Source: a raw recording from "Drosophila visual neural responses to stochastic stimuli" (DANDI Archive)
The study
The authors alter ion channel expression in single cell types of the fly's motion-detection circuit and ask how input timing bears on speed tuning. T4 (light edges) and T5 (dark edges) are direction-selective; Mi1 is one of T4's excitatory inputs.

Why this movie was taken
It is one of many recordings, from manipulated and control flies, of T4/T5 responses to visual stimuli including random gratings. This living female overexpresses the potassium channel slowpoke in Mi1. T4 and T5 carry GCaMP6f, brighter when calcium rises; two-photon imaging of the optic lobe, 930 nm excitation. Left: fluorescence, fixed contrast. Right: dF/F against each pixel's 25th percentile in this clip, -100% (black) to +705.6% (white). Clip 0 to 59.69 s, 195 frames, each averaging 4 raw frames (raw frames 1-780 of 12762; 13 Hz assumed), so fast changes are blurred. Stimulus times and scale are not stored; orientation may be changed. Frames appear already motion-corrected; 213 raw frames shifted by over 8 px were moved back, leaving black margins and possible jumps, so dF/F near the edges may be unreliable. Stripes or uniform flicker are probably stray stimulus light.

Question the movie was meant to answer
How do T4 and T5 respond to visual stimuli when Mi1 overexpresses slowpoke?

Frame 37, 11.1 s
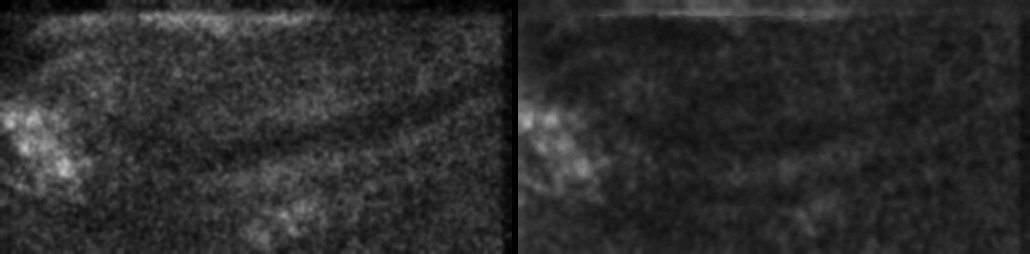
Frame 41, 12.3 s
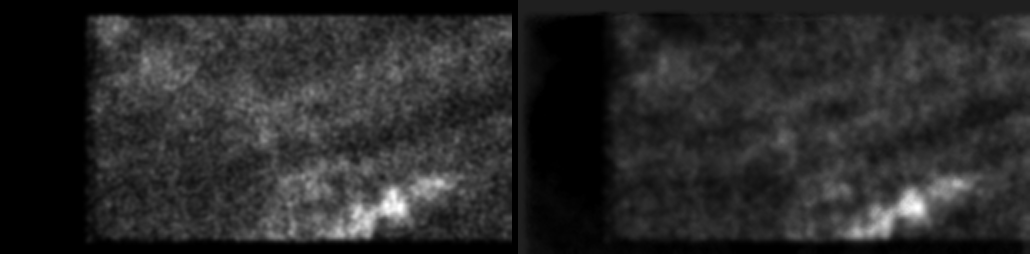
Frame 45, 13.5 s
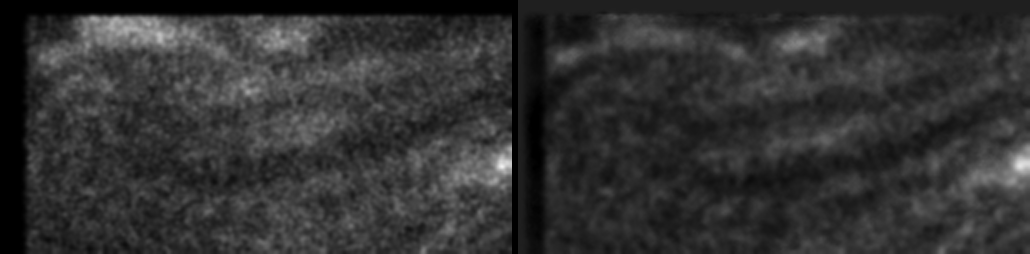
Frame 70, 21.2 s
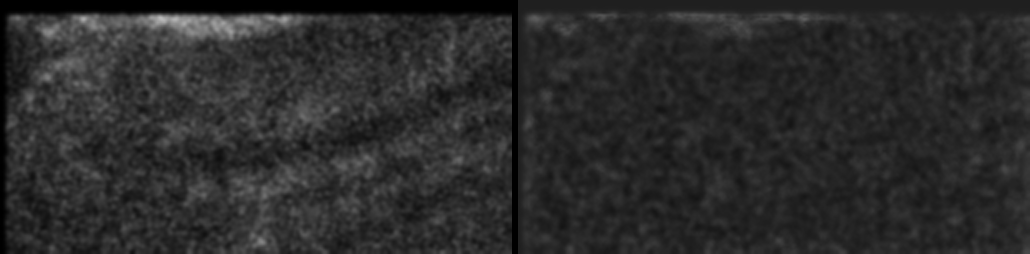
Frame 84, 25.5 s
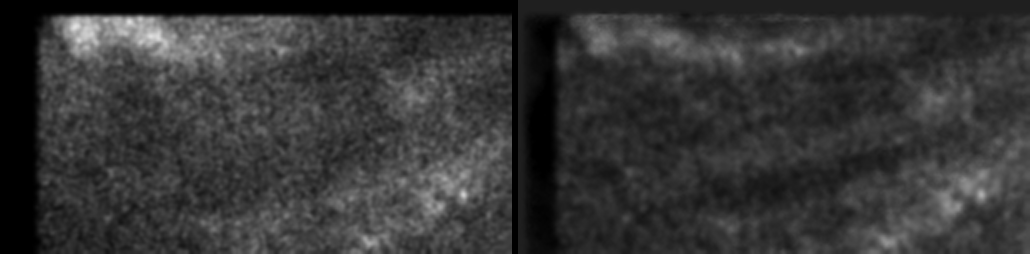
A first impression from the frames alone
Within each direction, the second pass looks weaker than the first, which could be an edge-polarity (T4 versus T5) difference. Seen: sweep 1 (12.3 s) and sweep 3 (33.8-34.8 s) make very bright, dense chains. Sweep 2 (25.5 s) is a looser set of moderate lumps, and sweep 4 (45.8-47.4 s) is mostly dimmer. Sweep 3 continues to a branched cluster at the far border (35.7 s), but sweep 4 fades before that border, with no new front after 47.4 s. Established: T4 signals light edges and gets direct Mi1 input; T5 signals dark edges and does not. Inference: if each direction was shown once per polarity, the weaker passes could be the T4 ones, as expected if slowpoke reduces Mi1 drive. This is a guess: tissue was displaced in both weaker sweeps (and in sweep 1), adaptation is possible, and T4 and T5 may differ in strength in control flies.

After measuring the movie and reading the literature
Weaker second sweeps are probably dark-edge responses
In six flies, with or without the potassium channel change, the second wave of activity in a direction was usually weaker than the first (9 to 11 of 12 pairs, depending on the measure), and stray light suggests the first wave came from a bright edge and the second from a dark edge, the opposite of the first reader's guess.

What could not be tested comes first: there is no stimulus log, no Mi1-driver control and only one pass per direction and polarity. Edge polarity is inferred.

T4 and T5 neurons send axons to shared layers of the fly's lobula plate, so a moving edge appears as a wave of bright terminals running along one layer. The movie has four waves, two in each direction. The first reader saw a weaker second wave in each pair and guessed that weak waves were T4, starved of Mi1 drive by slowpoke.

The observation is partly right. Wave 4 is weaker than wave 3 (ratio 0.55; 0.29 on steady frames). Wave 2 is only modestly weaker than wave 1 (0.84), its brightest frames (79-81) were overlooked and exceed wave 1 in peak (727 against 652), and with displaced frames dropped the column-peak ratio reverses to 1.13. That half is unsettled.

All five other movies show the same four waves at nearly the same frames, so this is a fixed protocol. Over six flies the second wave is weaker in 11 of 12 pairs by column peak, 10 of 12 by brightest pixels, 9 of 12 by summed signal and 9 of 12 on steady frames. Controls share it in 5 of 6 pairs by column peak but only 3 of 6 by summed signal, against 6 of 6 in slowpoke flies. A genotype contribution is therefore not excluded; three flies against three with CT1 controls cannot decide.

The background points to polarity. The darkest pixels brighten after wave 1, dim after 2, brighten after 3 and dim after 4: 24 of 24 steps in six movies, 23 of 23 on steady frames. A near-black corner in one control does the same (91, 104, 92, 102, 92). This is what stray screen light would do if waves 1 and 3 were light edges and 2 and 4 dark edges. By established preferences the first waves are mostly T4, reversing the first reader's assignment. Against this, 4 of 12 steps scale with pixel brightness, row striping gave no support, and one step in rec_15982407 is small amid drift.

Frame averaging, shifting and zero-filled margins could have made the wave 1-2 difference in this fly. They do not readily explain the background steps or the steadier controls. Whether T4 truly responds more, or order, edge contrast or focal plane favours the first wave, is untested.

Edge selectivity, and light and dark edges as a sorting probe, are established. The source paper was unreadable. This is a corrected, mostly ordinary observation, not evidence that slowpoke weakens T4.

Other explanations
1. First reader's reading (weaker passes = T4 weakened by slo): about 5%. Against: pedestal sign is the opposite in 24 of 24 steps; weakening also in 5 of 6 control pairs by column peak. For a slo effect of some kind: summed signal, 6 of 6 slo against 3 of 6 control pairs; but if the polarity is right, the weaker passes are T5, which gets no direct Mi1 input.
2. Same polarity twice with adaptation: about 5%. For: the second pass always comes later. Against: the screen changes in opposite senses after the two passes. Adaptation combined with opposite polarity is not excluded. Peak maps of passes 1 and 2 correlate weakly in 5 of 6 movies (Spearman 0.08 to 0.40; 0.69 in one), confounded by motion.
3. Tissue displacement as the main cause: about 15%. For: dropping displaced frames reverses the 2/1 column-peak ratio in main and rec_15983436 and cuts the count from 11 to 9 of 12 (few frames remain, 5-9 per pass). Against: rec_15982373 keeps all frames and gives 0.63 and 0.55; rec_15982917 gives 0.66 and 0.65 on steady frames.
4. Slow calcium rather than stray light makes the pedestal: about 10%. For: scaling in 4 of 12 comparisons. Against: the near-black corner follows it.
5. True T4/T5 amplitude difference versus order, edge contrast, focal plane or labelling density: not separable here.

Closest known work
Nearest: PMC7069908 (opened), review: T4 responds to moving ON edges, T5 to moving OFF edges. Same cells and edge logic. Left as new: only the recovery of unstored edge polarity from background light in these files, and an untested light-over-dark strength difference.
PMC13211874 (opened) and PMC8769539 (opened): ON and OFF edges in four directions used to identify T4/T5 axon terminals; same kind of probe, different manipulation or question.
PMC5582866 (opened): direction selectivity about 0.8 for ON and OFF edges; tuning, not relative population brightness.
PMC6884396 (opened): discusses ON/OFF asymmetry that could arise at or upstream of T4/T5.
PMC10673857 (opened): T4 and T5 differ in UV sensitivity; a different measurement.
PMC5737883 (opened): T4/T5 dendrite imaging for reverse-phi; little overlap.

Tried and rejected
Row-stripe power as a stray-light marker: no clear row excess in bright holds; counts against, or at least gives no support.
Peak brightness alone: display saturation caps it, mostly in strong passes.
Steady-frame restriction: run as the displacement test; it weakens the claim for sweeps 1-2 in main and rec_15983436 but leaves few frames, and steadiness was judged only from black margins, so focus changes are not removed.
Genotype comparison, column peak: slo 0.84, 0.71, 0.58 (2/1) and 0.55, 0.86, 0.66 (4/3); CT1 0.69, 0.67, 0.57 and 1.63, 0.63, 0.55. Ranges overlap. n = 3 against 3, one trial each; controls carry the CT1, not the Mi1, driver.
Pixel-map correlations as a T4/T5 identity test: too affected by motion.
PROCESSING: averaging 4 raw frames lowers brief peaks and, in shifted frames, blurs or mixes tissue positions, which can alter a single pass's strength. Zero-filled margins remove tissue from some passes. dF/F was not used. The excerpt holds one trial per direction and polarity, so order and polarity are confounded. These could produce the main fly's 2/1 difference; they would not readily produce a same-sign pedestal in six movies.

